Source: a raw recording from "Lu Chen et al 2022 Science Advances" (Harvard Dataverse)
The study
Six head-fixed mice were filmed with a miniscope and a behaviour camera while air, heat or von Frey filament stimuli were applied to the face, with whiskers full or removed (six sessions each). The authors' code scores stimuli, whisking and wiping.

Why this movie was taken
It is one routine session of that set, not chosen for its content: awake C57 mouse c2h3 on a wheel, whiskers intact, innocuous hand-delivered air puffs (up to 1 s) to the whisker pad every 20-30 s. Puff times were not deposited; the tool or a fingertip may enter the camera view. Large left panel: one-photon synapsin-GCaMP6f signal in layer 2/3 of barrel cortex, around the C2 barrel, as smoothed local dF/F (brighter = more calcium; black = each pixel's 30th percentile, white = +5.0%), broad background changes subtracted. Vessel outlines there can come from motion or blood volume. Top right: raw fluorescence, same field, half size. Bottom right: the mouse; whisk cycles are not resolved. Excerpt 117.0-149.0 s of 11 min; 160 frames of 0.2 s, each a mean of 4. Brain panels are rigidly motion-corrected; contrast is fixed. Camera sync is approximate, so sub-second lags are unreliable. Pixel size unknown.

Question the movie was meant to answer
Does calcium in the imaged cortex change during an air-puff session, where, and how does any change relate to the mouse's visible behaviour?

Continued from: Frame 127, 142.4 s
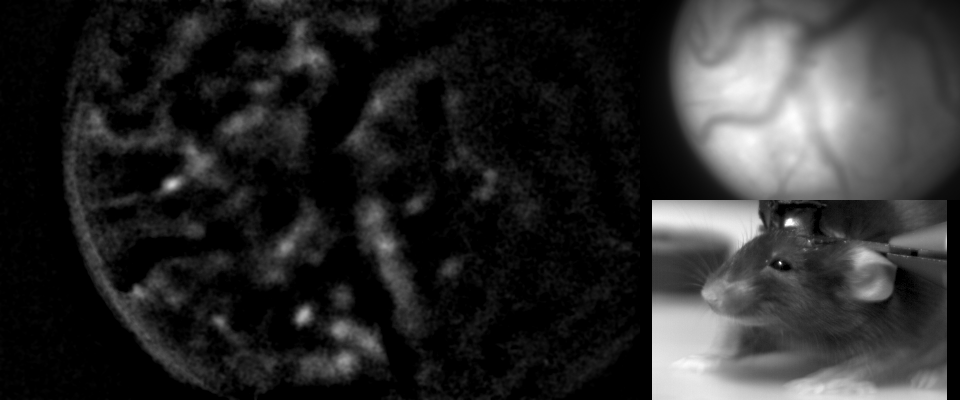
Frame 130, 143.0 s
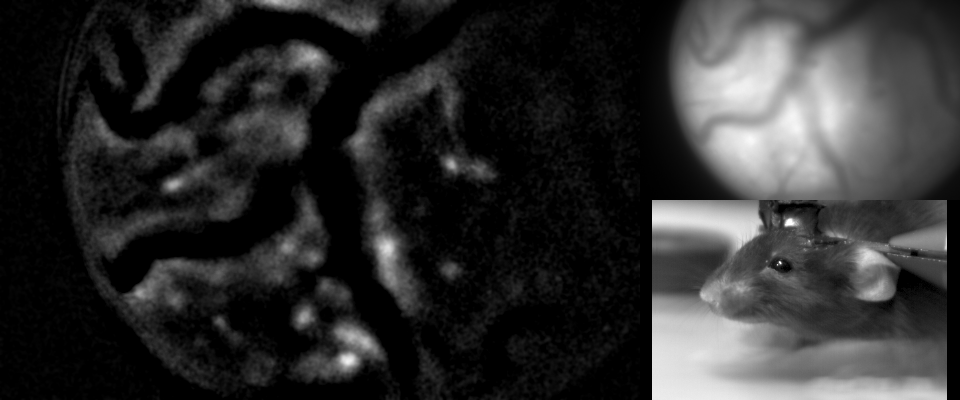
The mouse passes from defence back into running, while blood vessels in barrel cortex probably dilate. Its eye opens fully, the tool stays away and the forelimbs blur as the trunk stretches low by 143.0 s, although the ear is still folded. Nearly every vessel branch darkens progressively through 142.6-143.0 s, 1.2-1.6 s after the probable puff. Similar darkening followed the first startle and the movement onset at 133.9 s at comparable delays. In the raw image the lower branch is already about 8% wider than at rest, as it was on those occasions too, which strengthens the dilation reading. Neurovascular coupling or arousal could drive it, although movement resumes as well.

The glow lining the vessels grows or holds while raw brightness of the tissue between them falls, so absorption and background subtraction explain most of it. More convincing calcium changes are local. Across the central vessel, a compact spot emerges at 142.6 s and persists as a nearby one fades, while a site near the lower edge brightens. The band along the central vessel, which I could not interpret at 142.4 s, now has a brighter core. Core and lower-edge site sit where the strongest local patches appeared after the first startle, so the same small groups are probably active again. Touch, whisking and locomotion remain inseparable as drives.

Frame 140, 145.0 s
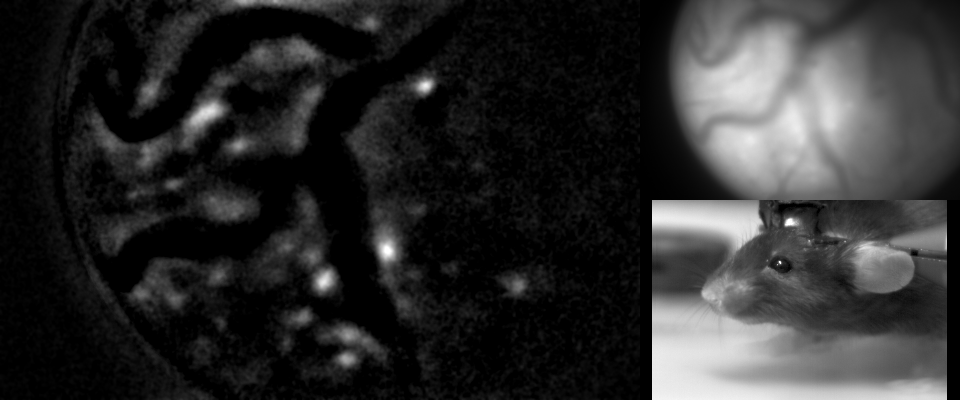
Barrel cortex moves from a vessel-bordered glow to a few strongly active neuronal groups as the mouse keeps running. The folded ear opens outward by 143.6-144.0 s, about two seconds after it folded and sooner than in the first response, so facial defence has relaxed while the eye stays open, the forelimbs blur and no tool is near the face.

Along the central vessel, the suspected neuronal core strengthens until 144.0-144.6 s as its surrounding glow fades, leaving a compact spot that supports calcium there. A site beyond the upper vessel emerges at 143.4 s and stays bright, right beside the place of the pair that fired strongly after the first startle. One on the near side of the central vessel builds through 145.0 s. An elongated site between the vessels strengthens from 144.0 s, while the earlier spot across them fades and the lower-edge site dims. These separate trends suggest local turnover, probably driven by whisking, locomotion or arousal more than lingering touch.

The vessels remain dark beyond three seconds after the probable puff, consistent with dilation maintained during running. In the raw image, however, their contrast and the width of the lower branch have already eased slightly from a peak near 143.4-143.6 s. Because black is a display floor, that partial recovery is hidden in the local panel.

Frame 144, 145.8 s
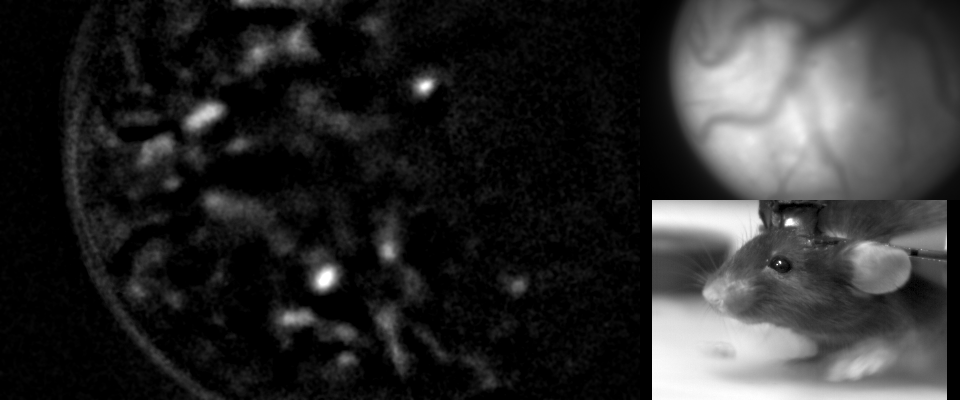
Two neuronal sites flanking the central vessel move in opposite directions while the mouse keeps stepping. The near-side site strengthens steadily and exceeds the display ceiling, so its neurons are probably still firing, while the far-side site dims over 0.8 s, close to GCaMP6f's decay, though loss of surrounding glow may add to its fall. A small site below the bright one also strengthens, and the spot beyond the upper vessel and the elongated one between vessels stay bright. This selective change supports local calcium activity. The forepaws shift position repeatedly, with the eye open and no tool visible, so whisking, locomotion or arousal are likelier drives than lingering touch.

The dark vessel bands break up within about 0.6 s, along with the glow beside them, while fine lower branches turn bright and the optical rim brightens. The suddenness is largely a display-floor effect: in the raw image vessel contrast relaxes smoothly and the widened lower branch narrows most of the way back. Raw fluorescence meanwhile recovers across the field. This fits dilation subsiding even though stepping continues, so the dilation was a passing response to the startle or run onset rather than a fixed companion of running; small focus changes could still contribute.

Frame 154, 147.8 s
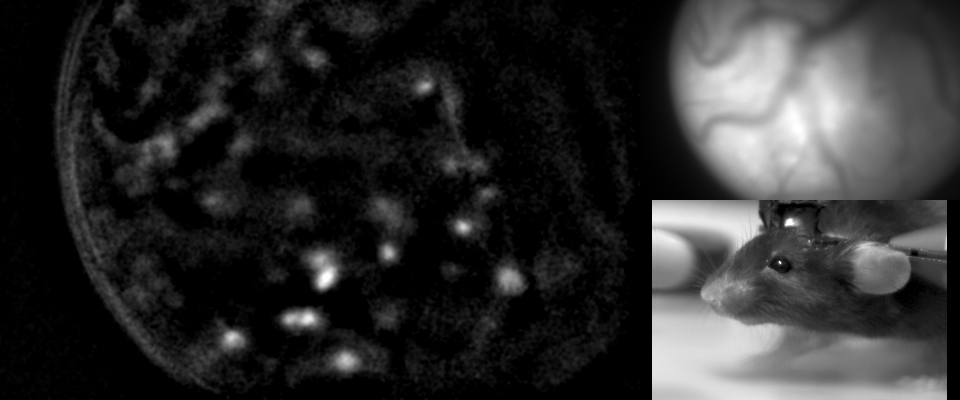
Barrel cortex shifts its activity toward other small neuronal groups as the mouse keeps stepping, and then a hand or tool returns. Near the lower edge, one spot emerges by 146.8-147.2 s and another strengthens by 147.8 s, while the elongated site below the brightest one resolves into a compact, brighter pair. The site beyond the upper vessel and the elongated one between vessels dim over about two seconds, so their firing probably tapers. Most of this turnover begins before the object is clearly visible at 147.4 s, favouring whisking, locomotion or arousal.

Across the vessels, two sites faint at 146.4 s strengthen at 147.4-147.8 s, as the object nears. Alerting or whisker contact could contribute, but camera timing and a newly outlined nearby vessel leave this uncertain. The eye stays wide and the ear unfolded, so no defensive reflex has begun, and the approach comes only about six seconds after the last probable puff.

The streak along the lower central vessel fades by 147.8 s, so it was probably partly vascular or optical.

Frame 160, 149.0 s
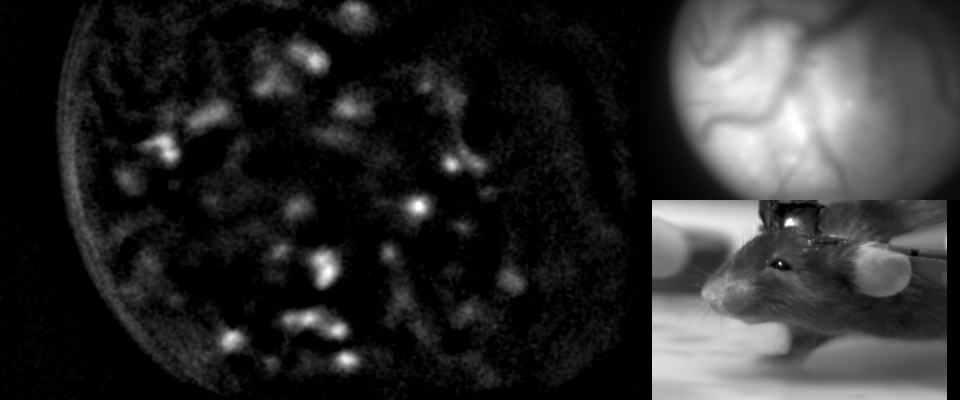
Barrel cortex shifts activity again among small neuronal groups, some of them used before, as the hand or tool withdraws and then approaches while the mouse keeps stepping. Across the central vessel, a spot emerges at 148.4 s and strengthens to the display ceiling by 149.0 s, while its two far-side neighbours that brightened at 147.4-147.8 s dim. This spot lies where activity also rose near 124, 127, 135-139 and 141 s, so one small group is probably being recruited repeatedly during running. It starts during withdrawal, before the eye narrows, so whisking, locomotion or alerting are likelier drives than a puff. Sites around the upper vessels also strengthen, with less certainty because the vessels change beside them.

The eye narrows slightly at 148.8 s and clearly by 149.0 s as the object returns, and raw fluorescence rises about 3% across the field, a smaller version of the change at 140.1-140.9 s. Early airflow, anticipation or a spontaneous blink could explain the narrowing; the unfolded ear shows no full defence yet.

Dark vessel bands appear and largely vanish by 149.0 s. In the raw image this is a small, smooth dip in vessel brightness over a second or more, far weaker than after the two startles, so its abruptness is mostly a display-floor effect and it does not count against dilation on those occasions.

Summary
Whisker touch reaches barrel cortex through the trigeminal nerve, brainstem and thalamus, while movement and arousal add their own drive. Brainstem circuits can close the eye and fold the ear without cortex. With the mouse still (117.0-120.8 s), the cortex was mostly quiet, with a few small active sites. Two probable puffs, at about 121.0 and 141.4 s, coincided with eye closure and ear folding; a single forepaw wipe of the cheek followed the first, at 123.2 s. Raw fluorescence rose about 9% across the whole field with the first startle, and about 8% from 139.7 to 140.9 s, before the second full defence. A pair of sites became very active (124.2-126.5 s) as the mouse stepped. During a pause (128.3-133.5 s) most sites tapered and the whole field dimmed by about 10%. Stepping resumed at 133.9 s and small groups kept turning over, several of them returning, through 149.0 s. After both startles and that run onset the vessels darkened and one branch widened by 7-11% over about two seconds, probably dilation; the surrounding glow was largely background subtraction.

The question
The movie answers this partly. Fluorescence changes on two scales. Compact sites, probably calcium, switch on and off around the vessels: compare 117.0 s with 126.5, 135.9 and 149.0 s. Neighbours moving in opposite directions (140.5, 145.8 s) argue against pure motion. A field-wide rise, seen only in the raw panel because the local panel subtracts it, accompanies startle, alerting and running; it probably mixes neuropil calcium with blood and focus changes. Both scales are richer during stepping and wane in the pause (131.1-133.5 s), so they follow behavioural state loosely, not individual steps. Other mice of the set, one with whiskers trimmed, also brighten field-wide when they start to move. A puff response is not isolated: the first field-wide rise coincides with movement, and the second precedes eye closure. Two probable puffs, inferred from behaviour, with unresolved whisking and uncertain camera timing cannot separate touch from movement or arousal.

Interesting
1. The same small sites returned. One along the central vessel and one near the lower edge peaked about 2-3 s after both startles, and the activity pattern away from vessels was similar then (correlation 0.62), less so after the self-initiated run (0.42-0.48) and near zero with the pause after the second startle. Another site across the central vessel recurred in every stepping bout. They may be movement- or arousal-sensitive groups, perhaps boosted by facial input. Confidence in recurrence is moderate, in cause low. Test: cell-resolved two-photon imaging across timed puffs and puff-free bouts, with whisking and pupil tracked.

2. The eye narrowed from 140.1 s, before the hand was clearly in view and before full closure, while the whole field brightened; a smaller version came at 149.0 s. This could be anticipation, early airflow, a spontaneous blink or, for the brain signal, focus or stray light. Confidence in the narrowing and brightening is high, in anticipation low. Test: timed puffs, sham approaches without air, approaches in darkness, and a calcium-independent reference channel.

3. Activity outlasted stepping: some sites strengthened at 128.9 s, then most tapered over seconds, slower than GCaMP6f decay alone, and raw fluorescence sank with them. Lingering arousal or unseen whisking could sustain firing; in other mice whisker-pad movement outlasts walking by seconds (PMC10238096). Confidence in the taper is moderate, in its cause low. Test: high-speed whisker video and pupil measurement at run offsets, then noradrenergic or cholinergic silencing.

